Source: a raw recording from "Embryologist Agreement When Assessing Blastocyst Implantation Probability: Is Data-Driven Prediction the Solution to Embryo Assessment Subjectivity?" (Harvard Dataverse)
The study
Time-lapse videos of human IVF embryos were graded for implantation probability by embryologists and by a model, to examine how far embryologists agree and whether data-driven prediction could help. There are no treatment or control groups.

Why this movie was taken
It is one recording of the collection, not chosen for what it shows, and may be uneventful. One living human embryo lies in a round culture microwell of a time-lapse incubator (EmbryoScope-type, inferred). Grey is label-free transmitted light at one focal plane, with no fluorescent marker; the large ring is the well wall. There are 470 frames about 15 min apart, from 0.3 h to 117.5 h on the instrument's clock (zero not stated, inferred insemination); frame 100 = 25.1 h, 200 = 50.1 h, 300 = 75.1 h, 400 = 100.1 h. No treatment is recorded; insemination method, culture conditions, pixel size, and this embryo's grade and outcome are not given. Frames were resampled to even steps, so a few repeat; the movie is compressed, shrunk to 360 px and not registered, the corner labels are blanked, and a later part with no embryo in view was cut. Abrupt whole-field shifts in position, focus or brightness are probably instrumental.

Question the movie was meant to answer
How does this embryo's appearance change over the recording, when does each visible change happen, and what could an observer use to grade it?

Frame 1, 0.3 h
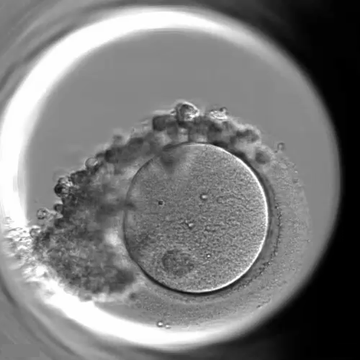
The system is a human egg at the very start of development, one large cell that carries the stored maternal RNA, proteins and mitochondria needed to run the first divisions. Around it lies the zona pellucida, the glycoprotein coat that binds sperm and later holds the blastomeres together, seen here as a broad, finely granular band beyond a narrow perivitelline space. Clumped cumulus and corona cells, the follicle cells that nourished the oocyte, still cover one side. ICSI eggs are normally stripped, so this probably points to conventional insemination, though it is not proof.

If fertilized, such an egg normally completes meiosis, forms two pronuclei, cleaves, activates its own genome around the four- to eight-cell stage, compacts and forms a blastocyst. The recording tests whether and when this embryo passes those steps, and how evenly, which is what graders score.

For now it is a single, round, uncleaved cell with evenly granular cytoplasm and a few small refractile inclusions. No pair of pronuclei is evident, so fertilization cannot be confirmed. A rounded, coarser patch near one edge could be a polar body lying over the egg, an organelle cluster or, less likely this early, a nucleus; one focal plane cannot decide.

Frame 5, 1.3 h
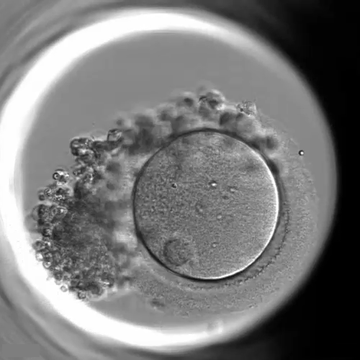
The egg remains in its quiet, undivided phase, and most of the activity is in its follicle-cell coat. The cumulus mass stays attached but rearranges. It draws its outer edge in from the well wall, and rounded cells stand out individually along its margin, gradually to 1.0 h and then abruptly by 1.3 h. The egg, its inclusions and the coat turn together by roughly 10 degrees in that last step, so probably the whole complex rolled or was shifted as the clump lost its hold on the wall, and some of the sharper cell outlines may come from focus. Cumulus cells are motile and their hyaluronan matrix can loosen, particularly with sperm enzymes, but no sperm is resolved here.

The coarse patch persists, gains a clearer circular edge and lies nearer the egg's margin. That favours a discrete body, perhaps a polar body lying over the egg, over a loose organelle cluster, though a nucleus is not excluded. No pronuclear pair or newly extruded polar body is seen, so fertilization remains unproven.

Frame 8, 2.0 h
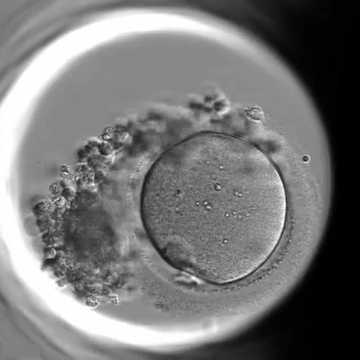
The egg has not divided, but its surface is changing beside the coarse patch. By 1.5 h the patch meets the egg's margin. At 1.8 h a refractile, flattened body appears just outside it in the perivitelline space, and the neighbouring egg surface flattens; both persist at 2.0 h. The body is probably polar-body material, either the first polar body rolling into profile or an early stage of second polar body extrusion. In other human eggs, sperm-triggered extrusion commonly begins within a few hours of sperm entry, so the timing allows it, but no furrow or pinching-off is seen. Because the patch still lies within the egg's outline while this body lies outside, the earlier polar-body reading of the patch is less secure; it may be a cortical cytoplasmic domain.

The egg keeps its size, so the widening space facing the cumulus probably reflects movement and focus. The attached cumulus cells continue to loosen into rounded cells, some beside pale, bleb-like spheres. No pronuclei are evident.

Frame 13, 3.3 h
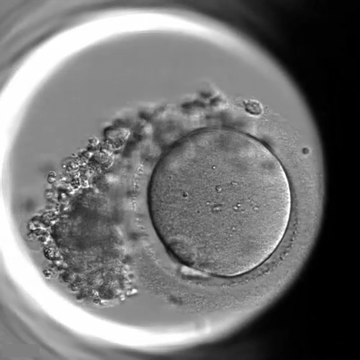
The egg remains in its undivided phase, and the possible polar-body site has persisted without further progress. The coarse patch stays under the cortex, most clearly rounded at 2.3 to 2.5 h and fainter later, so its changing definition is probably focus. The refractile body beside it remains outside the egg, while the neighbouring egg surface has become smoother. With no furrow or second body, this weakens active extrusion and fits better a first polar body pressed flat in the perivitelline space. Meiosis could still be completing out of view.

The small inclusions shift slightly relative to one another, consistent with slow cytoplasmic movement or a tilt of the egg.

The cumulus cells keep remodelling: the clump's lower margin draws farther from the wall, and pale, thin-walled spheres on its outer edge, clear from 2.3 to 2.8 h, fade by 3.3 h. These are probably large membrane blebs from stressed or dying cells that collapsed, retracted or left focus. No pronuclei are evident.

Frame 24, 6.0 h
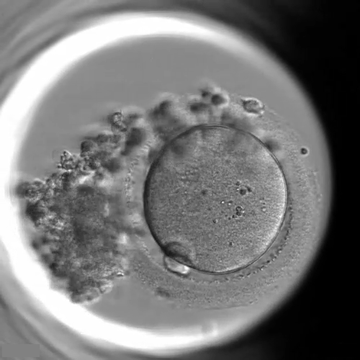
The egg is still undivided, but its interior is being repositioned. From 3.8 h the inclusions drift mostly together, by roughly a sixth of the egg's diameter, away from the cumulus side, and several sit closer together by 6.0 h. The outer zona and the debris on it barely move, so this is either the egg rolling inside its coat or slow streaming driven by its cytoskeleton. Other fertilized human eggs show cytoplasmic flows at this stage, but rolling could produce the same shift.

The refractile body slides along the perivitelline space toward the coarse patch and changes from a flat wedge to a plumper oval, which strengthens the polar-body reading. Beside it, the patch sharpens into a dark-rimmed dome. It may be a second body overlapping the egg or a cortical domain; no constriction separates it, and no pronuclei are evident.

The cumulus clump reverses its earlier retraction, spreading back to the well wall by 6.0 h, probably by cell crawling and re-adhesion or slumping of loosened matrix.

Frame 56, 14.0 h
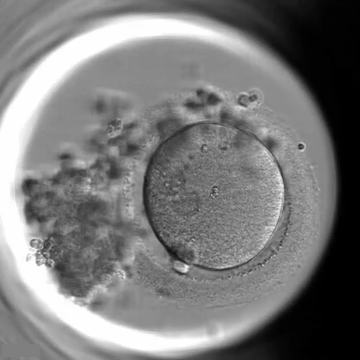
The egg now shows its first convincing sign of fertilization: pronuclei, the separate nuclei that form around the egg and sperm chromosomes. The faint textured patch present on the cumulus side at 6.0 h becomes a rounded domain with nucleolus-like spots by about 8 to 9 h. A second domain emerges beside it at about 9.5 to 10.5 h, and by 11 to 12.5 h two round outlines of similar size lie side by side, the first with more conspicuous spots. Both fade somewhat by 14.0 h, probably with focus. They sit well off-centre, and vacuoles could look similar, but paired outlines with internal spots make two pronuclei the best reading; a further one out of focus is not excluded.

The inclusions reverse their earlier drift. By about 9 h they have moved toward the cumulus side by roughly a fifth of the egg's diameter, while the pronuclei are forming there, and then the remaining cluster drifts partly back. The polar-body-like structure and adjacent patch stay nearly fixed. This favours cytoplasmic flow over rolling of the whole egg, perhaps driven by sperm-aster microtubules and cortical actin. No cleavage has begun.

The cumulus keeps loosening, with rounded cells emerging at its outer edge. An isolated cell on the coat resolves into two rounded bodies by 12.8 h, through division, fragmentation or separation of overlapping cells.

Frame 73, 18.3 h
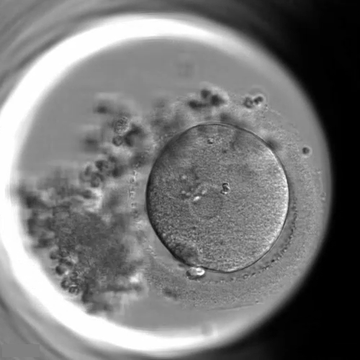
The zygote's two pronuclei, already side by side, now shift and polarise, as they do before the first mitosis. The outline nearer the egg's centre sharpens from about 16.8 h and moves centrally by roughly a tenth of the egg's diameter. The more spotted one stays against its cumulus side, clear around 17.3 h and fainter at 18.3 h. They do not visibly come closer: their centres stay about one pronuclear diameter apart. The pale spots, scattered at 14.0 h, gather along their shared border by 18.3 h. In other human zygotes, nucleolar precursor bodies collect at the pronuclear interface as chromatin polarises, while microtubules and dynein position the pronuclei. This strengthens the two-pronuclei reading. Spot alignment and pronuclear size match are features a grader could score. Both outlines are still visible, so pronuclear breakdown has not begun.

The refractile body slides along the perivitelline space while the cortical patch stays put, so they are probably separate structures; its polar-body identity remains likely.

Cumulus cells round up along the clump's wall-facing edge, which pulls away from the wall by 18.3 h, probably as adhesion weakens.

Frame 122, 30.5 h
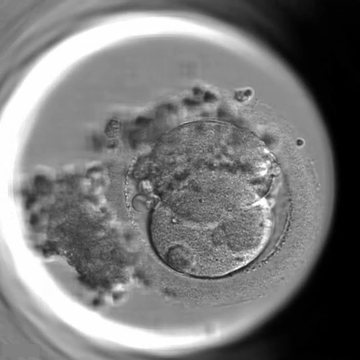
The zygote enters its first mitosis and cleaves, but untidily. Both pronuclear outlines and their spots are still present at 20.0 h and gone at 20.3 h, an abrupt loss that fits pronuclear envelope breakdown and strengthens the case for fertilization. From 19.5 h a second pale body also separates beside the refractile one. The cell stays round to 22.8 h, while a spindle is probably forming out of sight.

At 23.0 h the whole surface ruffles and draws in, consistent with actomyosin contracting at several sites rather than in one clean ring. Lobes form and shift, and at 25.0 to 25.8 h three are visible. The cleft between two of them is no longer seen by 26.3 h, through regression or overlap, and two main blastomeres remain by 26.5 h. Small vesicles, probably membrane-bound fragments, persist at both ends of the furrow to 30.5 h, and coarse mottling covers one blastomere.

The cortical patch vanishes as contraction starts, and an oval, coarse body lies free in the perivitelline space instead, so the patch was probably polar-body material pressed against the egg. From about 27 h that body lies over the other blastomere's margin. A second rounded domain there may be a nucleus, so multinucleation is unproven. Graders could score cleavage timing, irregular furrowing and fragmentation.

The cumulus clump draws away from the zona and the wall, with weakening adhesion.

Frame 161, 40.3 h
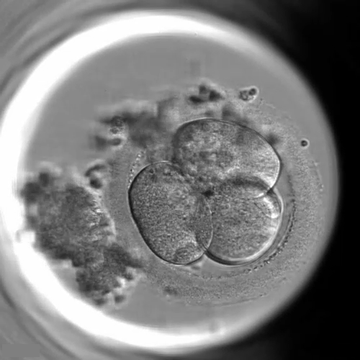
The embryo goes through its second round of cleavage, from two blastomeres to at least three and probably four. Through 34.8 h the two cells increasingly overlap, probably as they slide and change shape inside the zona. At 35.0 to 35.3 h they round up: a smaller rounded cell separates beside a large oval body overlapping the other blastomere. At 36.0 h another curved outline slides out at the separated cell's side, probably its daughter, and widens by 36.8 h. Between 36.8 and 37.0 h the other blastomere abruptly parts into two smooth cells, with bright membrane folds at their junction.

By 38.8 to 40.3 h three smooth, broad profiles meet centrally, so the fourth cell is probably overlapped in the upper one. About nine to ten hours separate the two cleavages, which suits a full cell cycle with DNA replication rather than a rapid, abnormal division.

The vesicles at the old furrow leave the margin soon after 37.0 h; they were probably resorbed or pushed between the cells, where coarse texture remains over the upper blastomere. A rounded domain at the margin of the left cell at 40.3 h favours an overlying polar body over a nucleus. Graders could score division timing, cell number, symmetry and reduced visible fragmentation.

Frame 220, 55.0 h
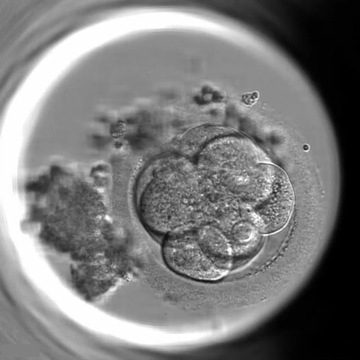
The embryo passes through a long interphase and then its third round of cleavage, reaching at least six blastomeres, probably seven or eight. From 40.3 to 50.0 h the three broad profiles keep their arrangement while the cells probably replicate DNA. A rounded outline, probably a nucleus, sharpens in the left cell by 45.3 h and is no longer distinct by 50.0 h; envelope breakdown or focus could explain its loss.

By 52.5 h new curved boundaries appear in the upper and lower cells, and by 55.0 h smaller rounded cells overlap throughout the embryo. Most divisions thus fall within about five hours, fairly synchronously, and the many daughters suggest a fourth cell was hidden earlier. In other human embryos, major genome activation occurs around these stages, but it cannot be seen here.

A small, clear-rimmed body over a lower blastomere may be a fragment, vacuole or displaced polar body. The cells still bulge separately, so compaction has not begun. Graders could score cell number, synchrony and evenness.

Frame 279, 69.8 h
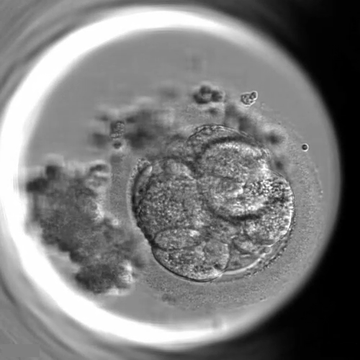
The embryo's cells first tighten their contacts, then begin a fourth, less synchronous round of cleavage. From 57.5 to 62.3 h the clefts between the lower and right-hand blastomeres fill in, the outline smooths, and some borders straighten. This probably reflects E-cadherin adhesion with changing cortical tension, although division and crowding inside the zona could contribute. It is not stable compaction: by 64.8 h smaller rounded profiles appear on the left and right, and a large round cell still bulges over its neighbours at 69.8 h. In other embryos, cells loosen contacts as they round up for mitosis. More than eight cells are likely, but overlap prevents a count.

Several small bodies replace the smooth profile of the right-hand blastomere and persist; they may be small daughters, fragments or both. The clear-rimmed body seen at 55.0 h also persists: it moves outward into the cleft between two blastomeres, where it can be followed to about 66 h. It is therefore a discrete body, probably a fragment or displaced polar body, rather than a vacuole inside a cell. A slender body beside the left cell may be of the same kind. Graders could score uneven size, asynchrony and fragmentation.

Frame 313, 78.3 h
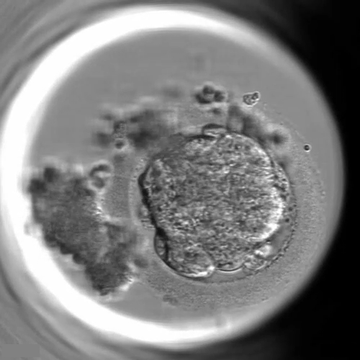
The embryo finishes a wave of division and then compacts into a morula. The large round blastomere of 69.8 h is replaced by two smaller rounded cells by 71.3 h, supporting mitotic rounding. New boundaries break up the broad left-hand cell by 73.3 to 74.0 h. The outline smooths briefly near 75 h, but at 75.5 to 76.5 h freshly rounded cells still bulge on the right and at the lower edge, so division is not over. Only from about 76.8 h do the clefts fill and borders fade, quickly, and by 78.3 h most cells form one smooth-edged mass that has drawn away from the zona, especially on the right.

In other mammalian embryos, E-cadherin contacts and actomyosin tension at the outer surface pull cells together, and polarity and sealing junctions prepare for the first lineage choice. Those molecules are probably acting here but are not visible. Horizontal streaking blurs internal borders at 78.3 h, but the changed outline supports real compaction.

Compaction looks incomplete: a rounded lobe bulges at the lower left, and small bodies remain at the top and lower right, either excluded cells or fragments. Graders could score compaction timing and excluded material.

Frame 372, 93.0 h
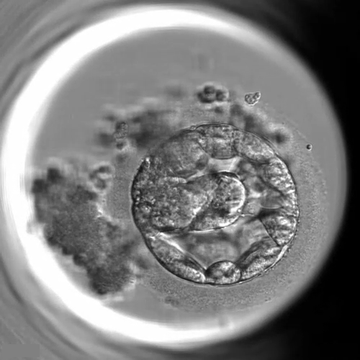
The morula becomes a blastocyst, with a slow build-up followed by rapid cavity formation. Broad lobes bulge again at 80.8 h, so the compaction seen at 78.3 h was not yet stable; the mass then stays packed while new cell outlines appear from about 85 h. Within 15 minutes, at 87.0 h, a rounded cell springs out of the mass on the cumulus side. It broadens and is drawn back against the surface by about 89 h, when other lobes bulge. This is probably mitotic rounding, with temporary exclusion possible. At 90.5 h many smaller cells are distinct, with clear pockets between some of them; the pockets enlarge and merge from about 91.5 h, and by 93.0 h a large cavity has opened.

In other mammalian embryos, outer cells pump sodium inward, water follows, and tight junctions trap fluid that opens and merges small spaces. The 90.5 h pockets fit that process. The outer cells now form a stretched rim, the presumptive trophectoderm, pressed against the zona with the perivitelline space nearly gone. A coarse cluster on the cumulus side projects into the cavity and is probably inner cell mass, though overlapping trophectoderm could contribute. Fine strands cross the cavity near its tip.

The peripheral bodies flatten along the zona and are no longer distinct, through incorporation, compression or defocus. The zona is not clearly thinner. Graders could score cavity timing, inner cell mass packing and trophectoderm evenness.

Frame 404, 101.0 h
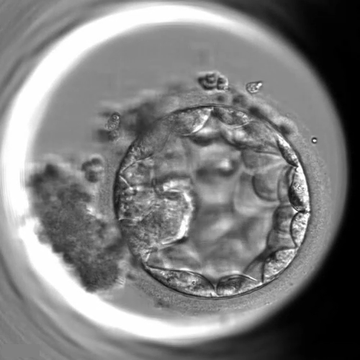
The blastocyst expands as its trophectoderm pumps fluid into the cavity faster than it leaks, but it suffers one sudden collapse. Its diameter grows by nearly a fifth overall, roughly 1.7-fold in volume if spherical. The zona is now clearly thinner, and cells and debris on it are carried outward, so it is being stretched.

Between 97.0 and 97.5 h the embryo shrinks about 9% in diameter, roughly a quarter of its volume. It then refills steadily, regaining its earlier size by about 100.3 h. The speed of the loss and slowness of recovery suggest that fluid escaped through a junction and was pumped back, though contraction could have squeezed it out. Trophectoderm cells thicken and round as the wall slackens, and a round cell or bleb beside the inner cell mass at 97.5 to 97.8 h is drawn back by 98.3 h. The rounded wall cell at 98.3 h follows the collapse, so it cannot be its trigger. In the opposite wall, however, a cell domes inward from 96.8 h and two smaller profiles are there at 97.3 h, probably a division. Rounding during division can briefly open the seal in other blastocysts [PMC11247853], but one coincidence proves nothing.

The rounded lobe at the tip of the presumptive inner cell mass merges by 94.3 h. The cluster then draws back as its tethers disappear, strengthening its identity. Graders could score expansion, collapse, a compact inner cell mass and trophectoderm continuity. Hatching has not begun.

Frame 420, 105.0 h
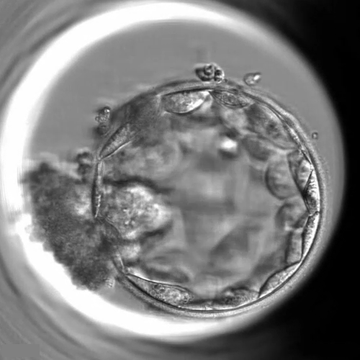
The blastocyst keeps expanding, now without another visible collapse, so fluid pumping by the trophectoderm clearly outpaces leakage. Its diameter grows by about 15% in four hours, roughly 1.5-fold in volume if spherical. That is about 3.5% per hour, close to the rate before the collapse at 97 h, so pumping has resumed its earlier pace rather than accelerated, and the collapse left no lasting break in the seal. The zona thins to less than half its previous width, consistent with stretching, though enzymes could also be softening it. It still looks continuous, so hatching has not begun.

The trophectoderm yields too: a plump wall cell beside the inner cell mass flattens into a thin spindle by 105.0 h, while others stay thicker.

The inner cell mass changes from an angular, tethered block to a smooth dome by 102.3 to 103.8 h, probably as its cells tighten contacts and lose side attachments. Its blurred, more pointed outline by 105.0 h may be focus as the embryo swells. Graders could score full expansion, zona thinning and a cohesive inner cell mass.

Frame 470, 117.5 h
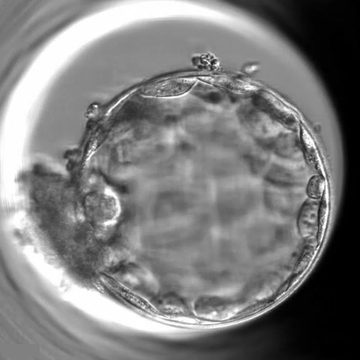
The blastocyst keeps expanding but slows, because growth is now broken by repeated small shrinkages. Its diameter grows by about 12% in 12.5 hours, mostly by 111.3 h. It loses about 2.5% of its diameter between 107.3 and 108.3 h, nearly 4% between 111.3 and 112.0 h, and about 2% between 115.5 and 116.0 h, re-expanding each time; the middle loss takes until about 114.8 h to regain. Trophectoderm pumping is therefore still working but probably meets brief leaks or contractions as the wall and zona resist stretch. In other human blastocysts, such oscillations can be part of normal expansion [PMC11247853]. None is a large collapse. The zona is now a very thin line without an evident breach, so hatching has not begun.

The presumptive inner cell mass regains a smooth dome by 107.0 h, supporting focus as a cause of its pointed outline at 105.0 h. A small round cell or bleb protrudes from its tip at 110.8 h and is gone by 111.0 h. After 111.3 h its visible profile shrinks to a small, rounded cluster against the wall. Tighter packing or flattening could explain this, but so could tilt out of the focal plane; cell loss cannot be excluded.

The trophectoderm thins further beside the cumulus, yet opposite it a plump cell bulges inward at 115.5 h and a small round cell lies nearby at 117.5 h, through division or reshaping. Graders could score full expansion, the repeated shrinkages and an uneven but continuous trophectoderm; inner cell mass size needs other focal planes.

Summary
A fertilized human egg runs its first divisions on maternal stores, then adhesion, fluid transport and lineage separation build a blastocyst. This egg stayed single-celled for its first day. Two probable pronuclei formed between about 8 and 11 h, lay side by side, lined their nucleolus-like spots along the shared border by 18.3 h and vanished between 20.0 and 20.3 h. An irregular cleavage began at 23.0 h, passed through three lobes and gave two main blastomeres with small vesicles by 26.5 h. At least three cells, probably four, were present by 37 to 40 h, and probably seven or eight by 55.0 h. Contacts tightened at 57.5 to 62.3 h, relaxed during further division, and tightened into a morula at 76.8 to 78.3 h, with lobes bulging again at 80.8 h. Fluid pockets at 90.5 h became a large cavity by 93.0 h. Presumptive trophectoderm, probably pumping ions with water following, then stretched the embryo to about 1.7 times the egg's original diameter by 117.5 h, despite one sudden collapse at 97 h and three small shrinkages after 107 h. The zona thinned to a fine line without an evident breach, and hatching was not seen.

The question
The movie answers partly. The stage sequence is clear: an uncleaved egg (0.3 to 22.8 h), two cells (26.5 h), at least three (40.3 h), many small cells (55.0 h), a compacting morula (78.3 h), a cavity (93.0 h) and a greatly expanded blastocyst (105.0 to 117.5 h). An observer could grade pronuclear fading, cleavage timing and evenness, the irregular first furrow, fragmentation, compaction, cavity timing, expansion, collapses and trophectoderm continuity. Exact cell counts and multinucleation remain uncertain because cells overlap in one focal plane, a further pronucleus out of focus is not excluded, and final inner cell mass size is unresolved. Without a recorded grade or outcome, the movie cannot show whether these features predict implantation.

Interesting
1. Egg inclusions drifted away from the cumulus by 6.0 h and back by about 9 h, as the pronuclei were forming on that side, while the cortical patch stayed nearly fixed. Cytoskeletal flow that positions organelles and pronuclei is moderately likely, although tilt could contribute. Particle tracking through focal stacks, with actin or microtubule inhibitors in mouse zygotes, would test it.

2. Contacts tightened twice and loosened again before the cavity formed. Mitotic rounding may repeatedly oppose adhesion and surface tension. I am fairly confident of the shape changes, less of the cause. Imaging E-cadherin, myosin and chromosomes in mouse embryos would test whether loosening follows mitotic entry.

3. The blastocyst lost about 9% of its diameter, roughly a quarter of its volume, between 97.0 and 97.5 h and took nearly three hours to refill. A trophectoderm cell opposite the inner cell mass domed inward and probably divided just beforehand. A dividing cell may have briefly opened a junction, but confidence is low from one event, and contraction could do the same. Comparing mitoses with shrinkages, including the three smaller ones after 107 h, across the collection, and following a fluid tracer in mouse blastocysts, would separate these.

